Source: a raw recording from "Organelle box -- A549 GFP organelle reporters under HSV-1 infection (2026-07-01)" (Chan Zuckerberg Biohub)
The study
Live A549 human lung adenocarcinoma cells, each well carrying one GFP-tagged organelle marker, are filmed uninfected or with mCherry-tagged herpes simplex virus 1 (HSV-1) at MOI 3, on a spinning-disk confocal.

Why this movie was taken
It is one field of many in a collection pairing organelle reporters with label-free, virus and DNA images; it was not chosen for what it shows. This is infected well B5 (16 fields); uninfected control fields come from well A5. Top left: GFP-tagged G3BP1, a stress-granule marker, as a maximum projection that may not span the cells' whole depth. Top right: label-free phase, reconstructed from brightfield, one plane. Bottom left: virus mCherry, which fills infected cells, one plane. Bottom right: Hoechst (DNA), one plane. There are 7 frames, at 0, 3, 6, 9, 12, 15 and 18 h after virus was added; 0.351 µm per pixel. Cells can move, divide or detach unseen between frames. Fluorescence is reduced in size and shown with fixed contrast and gamma 0.7; the brightest parts can saturate. Bleaching, drift and focus are uncorrected. Fields of one well may overlap and are not independent replicates.

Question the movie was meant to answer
Do G3BP1 distribution, cell shape, nuclei and virus mCherry signal change over 18 h after HSV-1 is added, and if so how and when?

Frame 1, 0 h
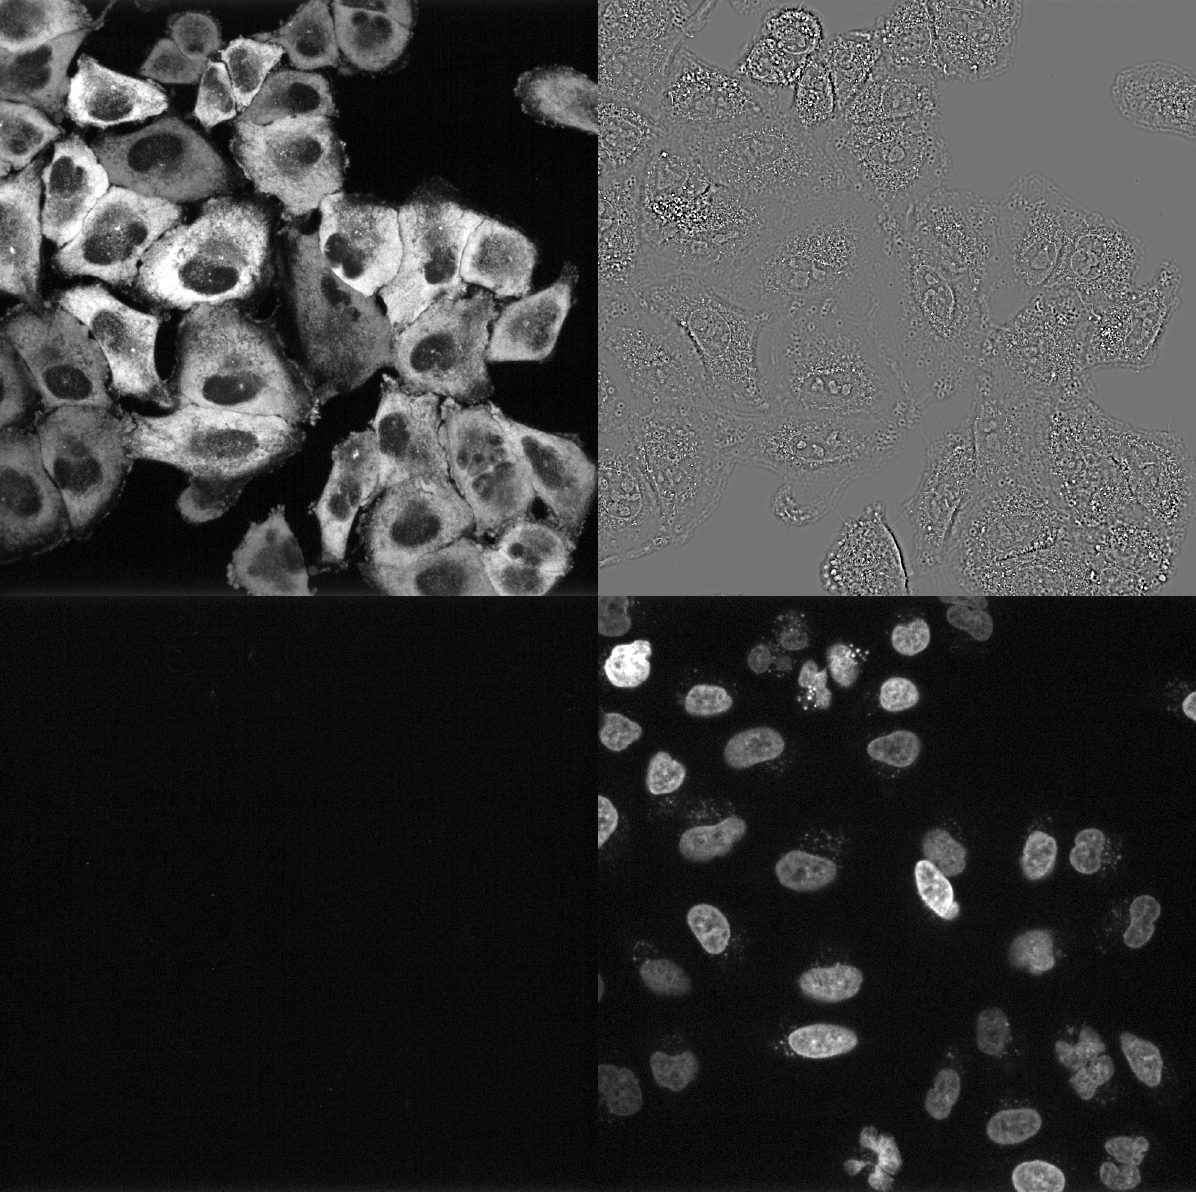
These A549 cells are lung epithelial tumour cells growing as flat patches with open gaps between them. G3BP1 is an RNA-binding protein that normally stays dispersed in the cytoplasm. When stress stalls translation, usually through eIF2α phosphorylation, free mRNA exposed by polysome run-off lets G3BP1 condense into stress granules. HSV-1 tests this switch: its double-stranded RNA can activate PKR, but in other work viral proteins such as ICP34.5, Us11 and vhs counter PKR signalling or granule assembly. Viral transcription, DNA replication and capsid assembly take place in the nucleus, so nuclei and cell shape may change too.

At 0 h the cells look unstressed. G3BP1 fills the cytoplasm and is largely excluded from nuclei, with only a few isolated bright specks rather than the many granules of a stress response. Its level differs several-fold between neighbours, probably from uneven reporter expression. Cells are spread and in contact, with ruffled free edges. Most nuclei are smooth ovals, though several are lobed or fragmented-looking, a pre-existing irregularity that infection cannot explain this early. Faint Hoechst dots beside some nuclei are probably dye in lysosomes. Virus mCherry is essentially absent, as expected before viral genes are expressed; single particles may be too dim to see.

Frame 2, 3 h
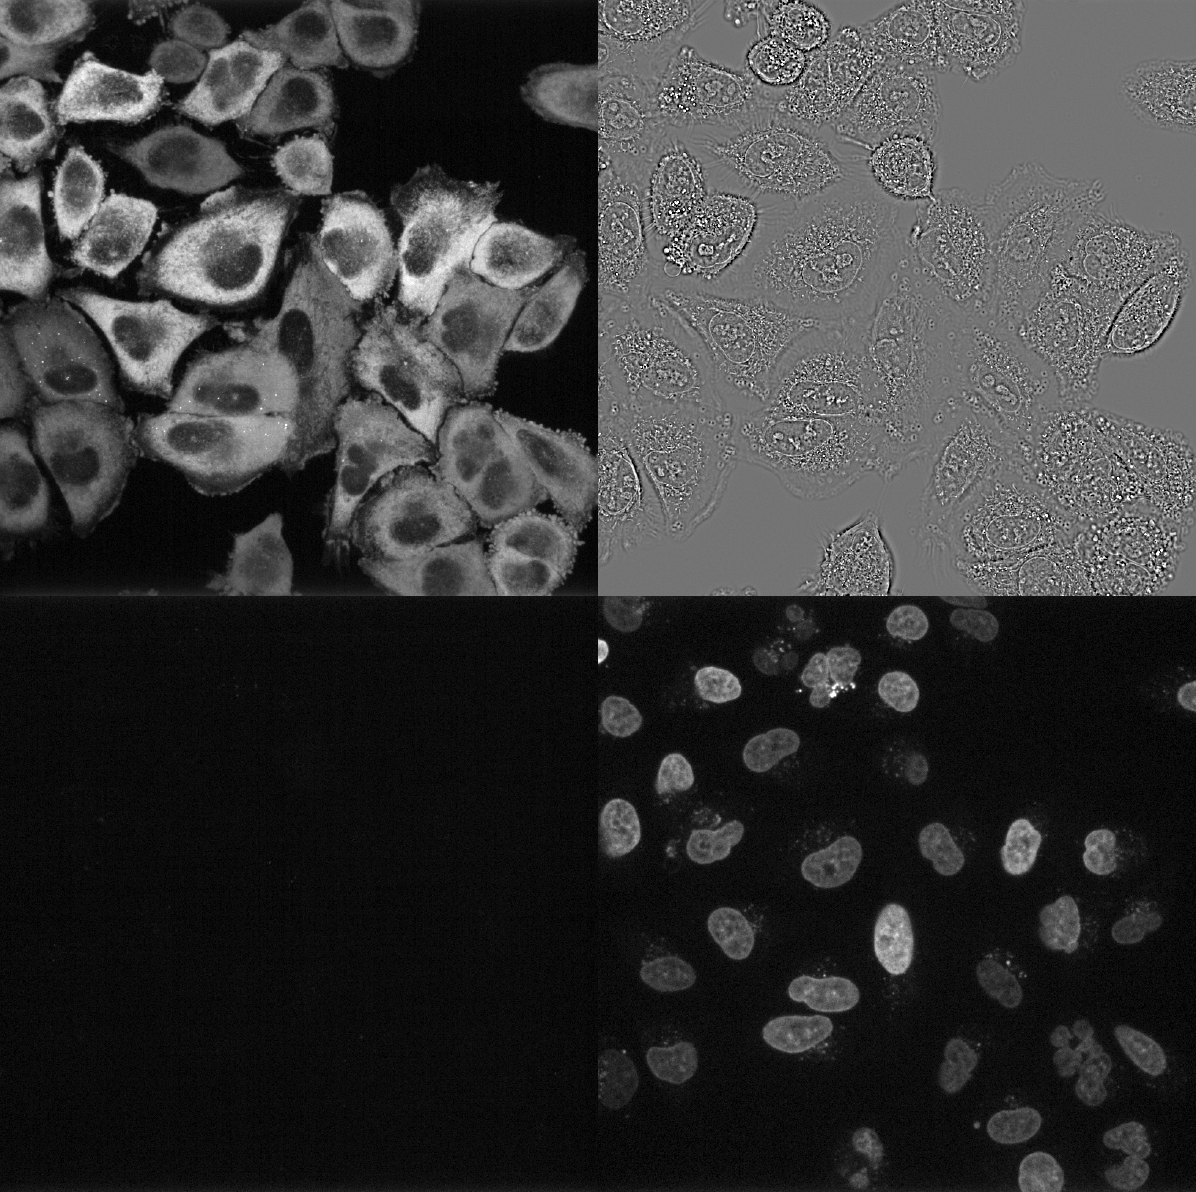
Some cells are loosening their hold on neighbours and substrate, two have become one, and a few begin to condense G3BP1. In the upper patch, several formerly abutting cells have drawn in and separated. One broad cell has contracted into a compact, nearly round body, and others now have knobbly edges with thin processes, probably retraction fibres, spanning the gaps. Actomyosin contraction and weakened adhesion would do this. Early viral action is possible, but so are ordinary motility or handling stress, and most cells remain spread.

Two small G3BP1-rich cells that shared a clear border at 0 h now look like one body, with their lobed nuclei clustered in a single cytoplasm. Membrane fusion is likely; re-joining of recently divided sisters is also possible.

Three neighbouring cells have gained scattered bright G3BP1 dots in an otherwise smooth cytoplasm. These could be small stress granules formed as translation falters, perhaps through PKR, but most G3BP1 stays diffuse and most cells have no such dots. Without a translation marker, their identity is a guess.

Virus mCherry is still undetectable, so these changes precede visible reporter expression. Nuclei show no clear reorganisation; the lobed ones were already so.

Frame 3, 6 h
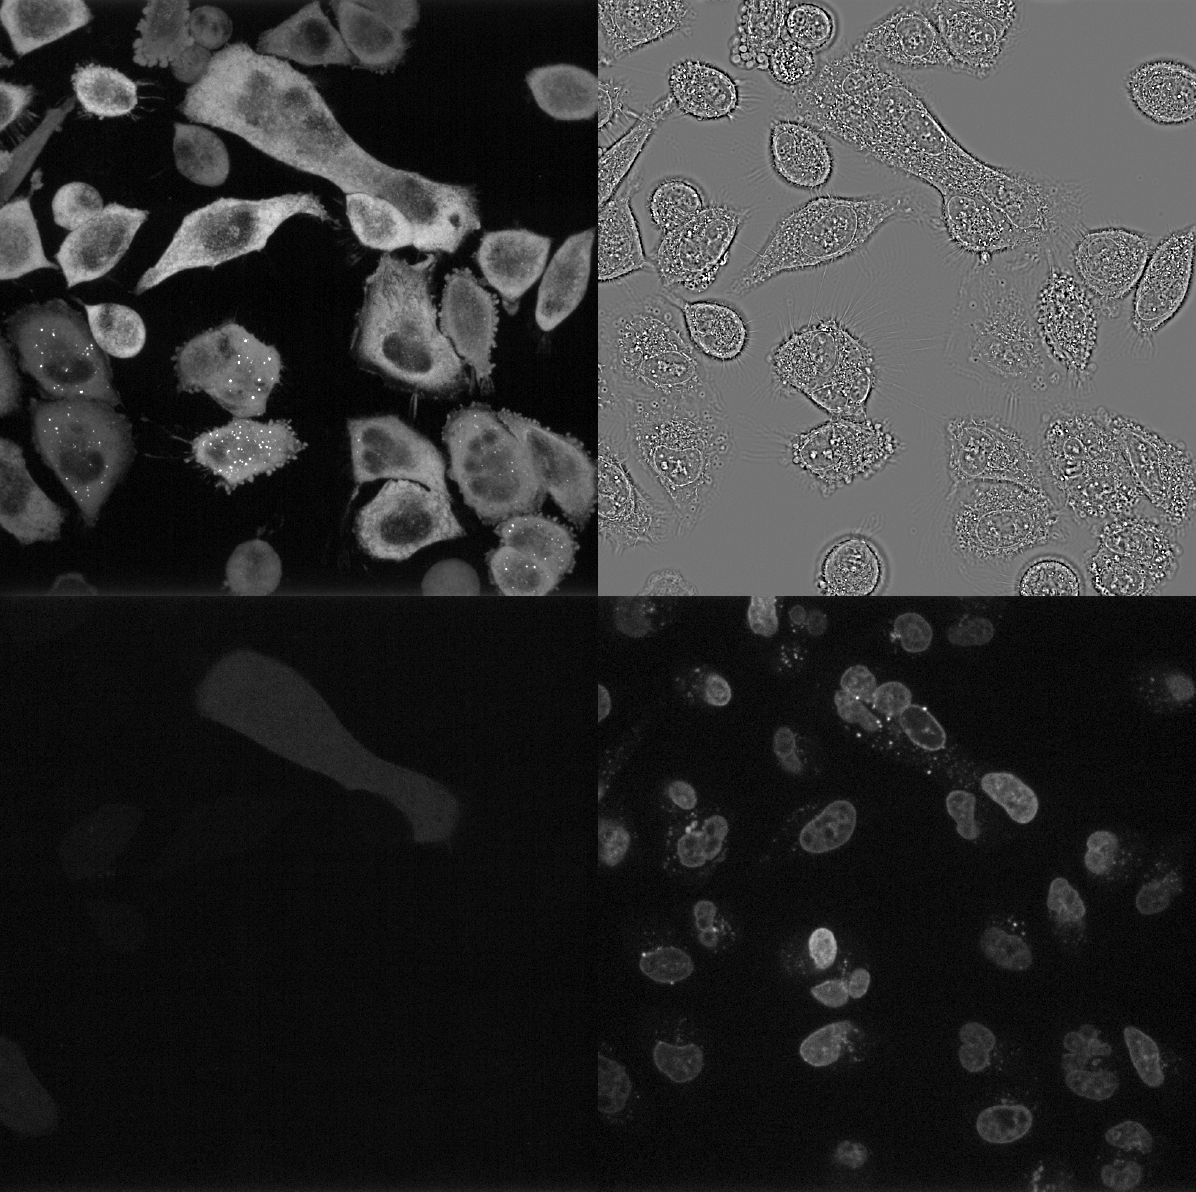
Viral gene expression has become visible, and the cells that show it are not the ones condensing G3BP1. Virus mCherry fills one long cell near the top, one at the lower left edge and, very faintly, a few others; their G3BP1 stays smooth. The long body holds several nuclei and shares even mCherry and G3BP1 throughout, so neighbours have probably fused through viral glycoproteins, although the fusion itself fell between frames. Its clustered lobed nuclei with bright Hoechst dots match the pair already merged at 3 h, so that body was probably its seed.

The cells dotted at 3 h now carry brighter G3BP1 foci, joined by a left-hand neighbour and some cells at the lower right. This growth strengthens the stress-granule reading. These cells lack detectable mCherry, so PKR may be stalling translation and viral expression in them, while viral antagonists suppress granules elsewhere. That is a guess; general stress remains possible.

Retraction has spread abruptly, with G3BP1-filled cell area falling by about a quarter since 3 h and many cells rounded or spindly and trailing fibres, including mCherry-negative ones. Hoechst marks the rim of some nuclei more sharply, perhaps early chromatin displacement by viral replication.

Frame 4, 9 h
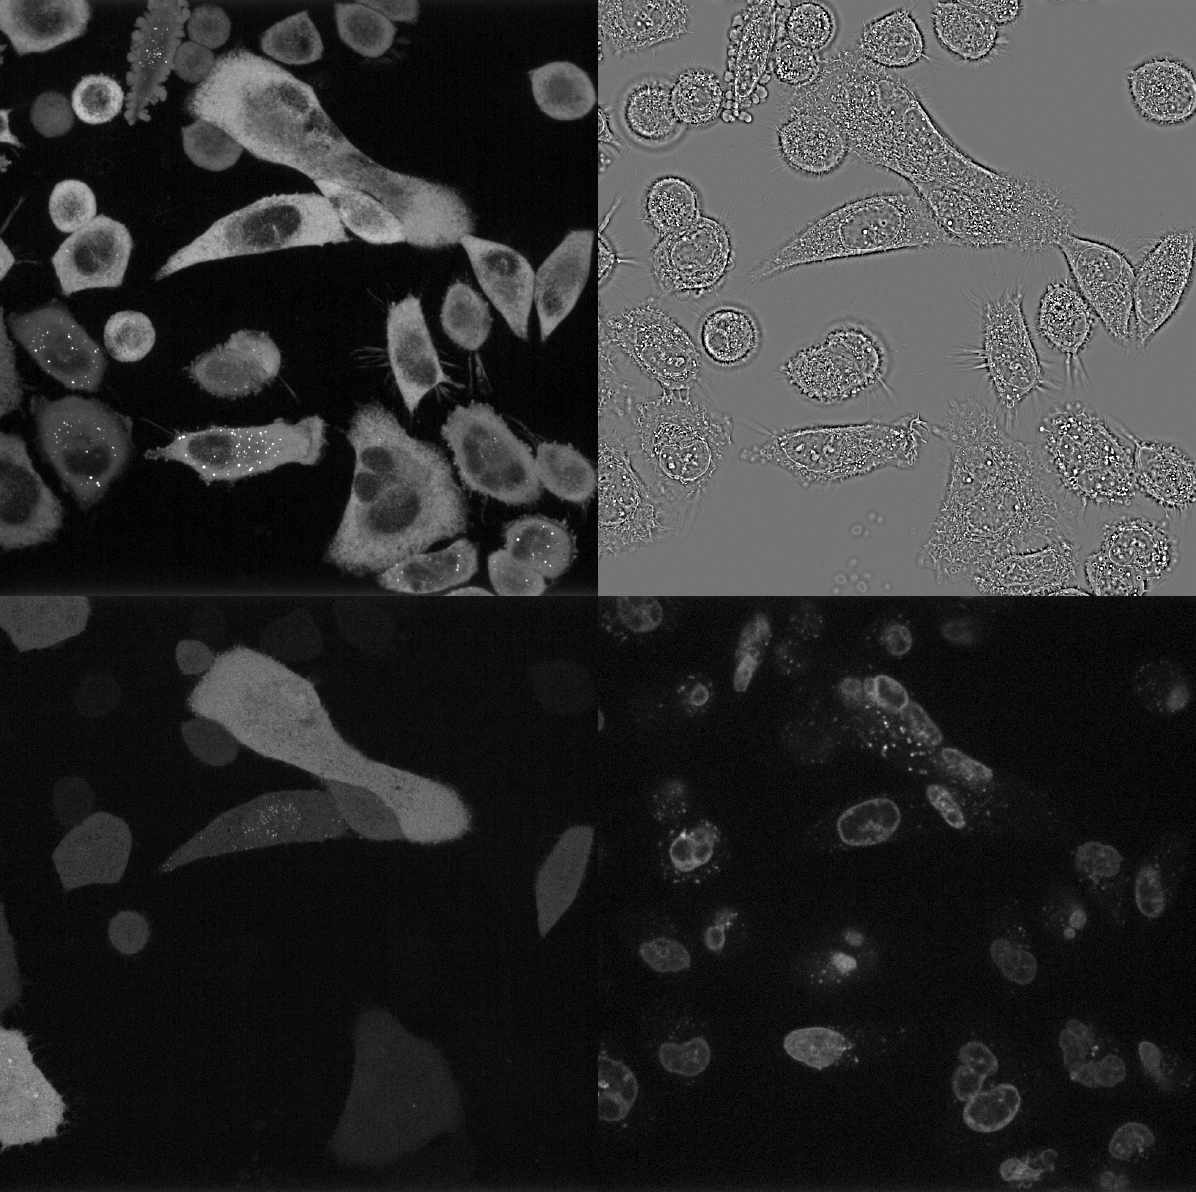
Viral expression is now accelerating across much of the field, and its separation from G3BP1 condensation mostly holds. Virus mCherry has brightened strongly in the long syncytium and the lower-left cell and become visible in many other cells, almost all with smooth G3BP1. Most dotted cells still lack detectable mCherry, including the knobbly cell at the top that has newly formed foci, but one dotted cell at the lower right is faintly positive, so foci and early viral expression can share a cell. This still fits PKR-driven translational arrest where viral expression lags and viral suppression of granules where it succeeds, though neither is measured. Foci are reversible or transient: one central cell has lost most of its dots while its mCherry is barely, if at all, above background.

Two abutting cells at the lower right have become one broad mCherry-positive body with several nuclei, supporting virus-induced fusion. In the spindle cell, mCherry spots fill the nucleus, with a few at its trailing tip and margin, while Hoechst thins inside and sharpens at the rim, probably as replication compartments expand and viral structural protein or capsids accumulate. Retraction continues, even in mCherry-negative cells, but one dotted cell has re-spread.

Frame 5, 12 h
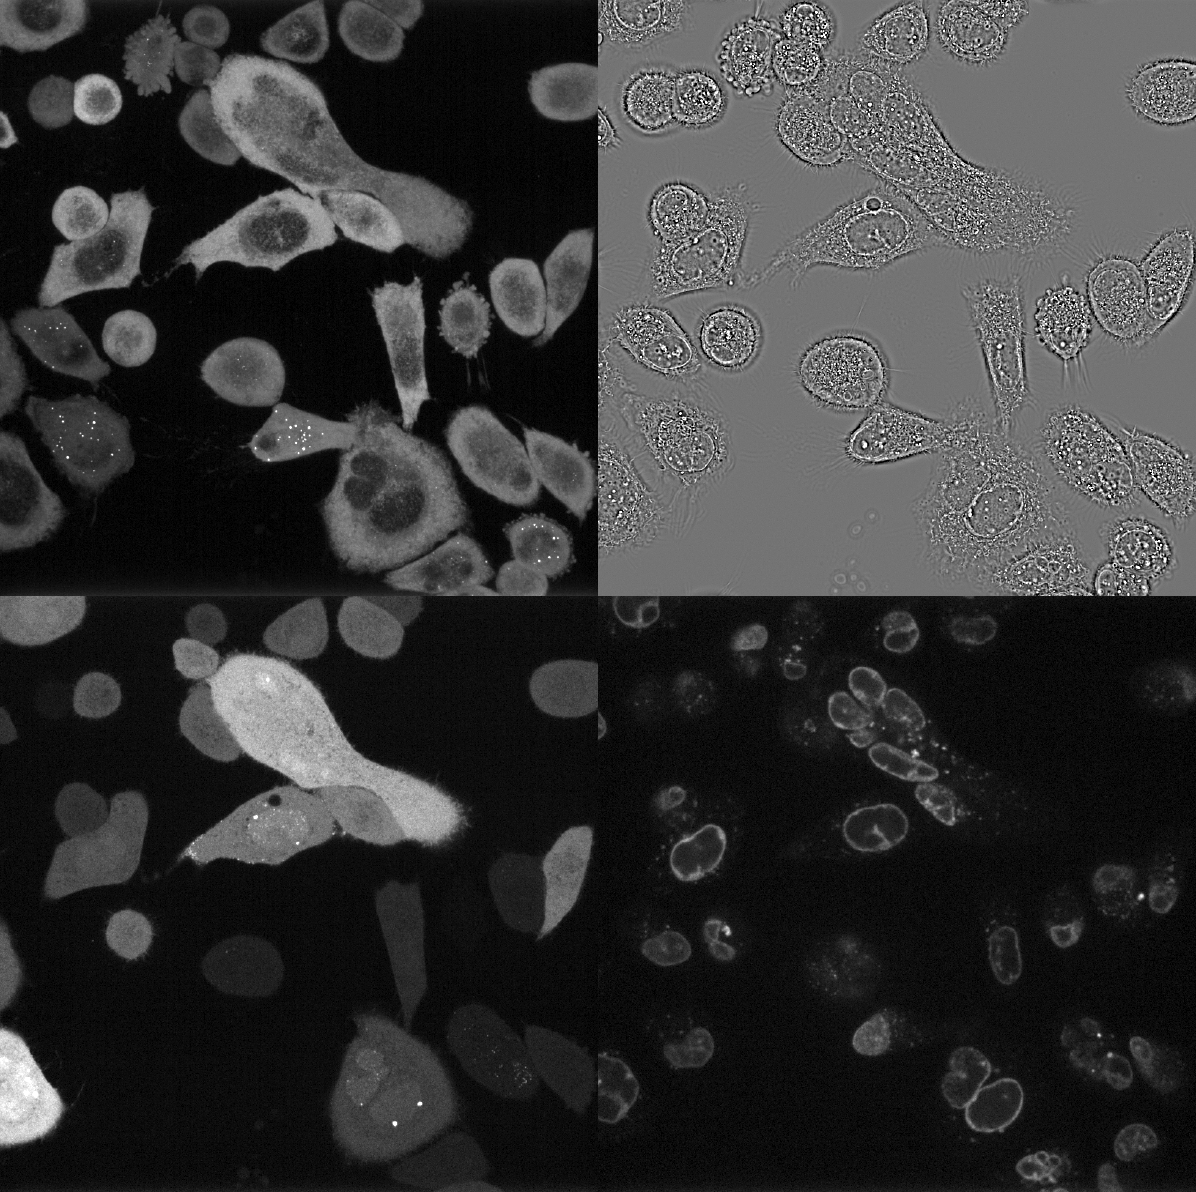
Viral expression has moved into a late-looking stage in the most advanced cells and is starting in many others. Virus mCherry is brighter in nearly every positive cell and newly visible in several smooth-G3BP1 cells. The spindle cell's mCherry puncta have become denser at its trailing tip and margin, and its nucleus is brighter; the puncta are probably particles or tagged protein exported to the edge. Puncta have appeared in a lower-right oval cell, many over one of its nuclear lobes, and mCherry now concentrates in nuclei of the lower-right syncytium. Hoechst is increasingly confined to the rims of many infected nuclei, consistent with replication compartments displacing chromatin.

The split with G3BP1 foci mostly holds: the strongly dotted cells remain mCherry-dark, even one that has crawled up to touch the syncytium, leaving faint G3BP1-positive membrane trails, so it has not fused. The faintly positive dotted cell below that syncytium lost its brightest foci as its mCherry brightened, and the central cell that had lost most dots now shows clear mCherry while keeping a few small foci. Viral suppression of granules could explain both.

Several positive cells have re-spread or smoothed their edges, while a dark cell and one barely positive cell have contracted into knobbly bodies, so retraction does not simply follow viral expression.

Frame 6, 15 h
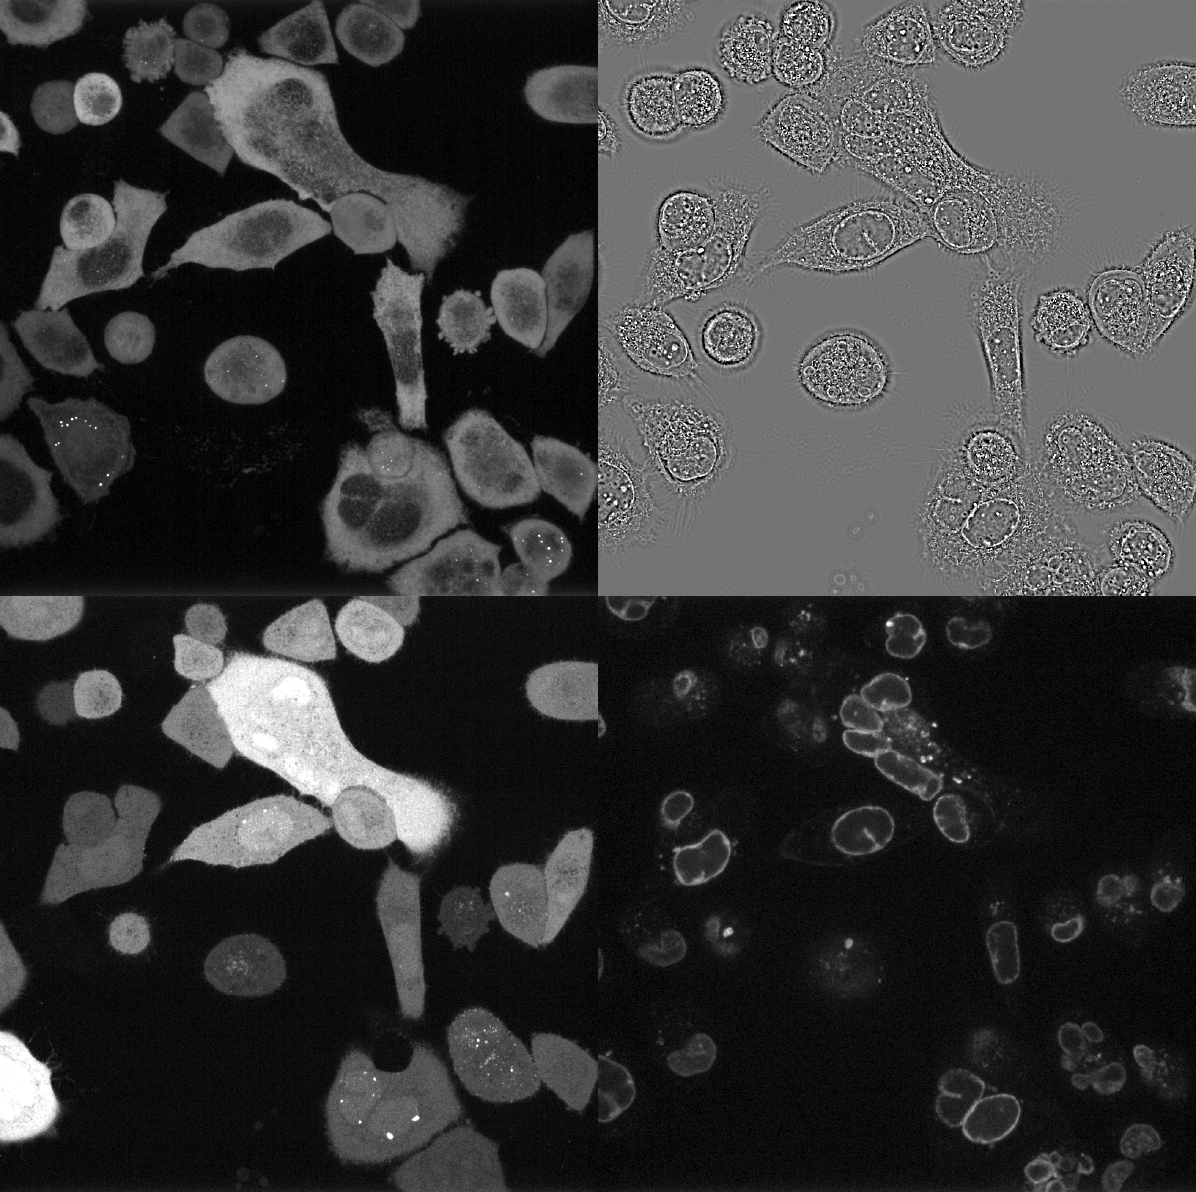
Viral protein is still building up, and several granule-bearing cells lose their G3BP1 foci as viral expression reaches the limit of detection. The upper of the two dotted cells at left has lost most of its foci and shows the first trace of mCherry; the knobbly cell at the top is also just becoming positive. This ordering suits viral antagonists releasing translation, although relief of stress could do the same.

The strongly dotted cell beside the lower-right syncytium has pulled off its substrate and rounded up into a dent in the syncytium, exposing more G3BP1-positive membrane remnants. It stays mCherry-dark against its bright neighbour, so it has not fused, yet few foci remain; here focus loss has no visible viral counterpart. The central round cell combines small G3BP1 foci with strong mCherry and nuclear-region puncta, so the split is not absolute.

Virus mCherry brightens in most positive cells, and in the long syncytium it concentrates in nuclei whose Hoechst is mostly at the rim, as expected if tagged protein enters enlarged replication compartments. More puncta appear in several cells, including the lower-right syncytium, while the spindle cell has lost most of its trailing-tip puncta, through release, transport or leaving the plane.

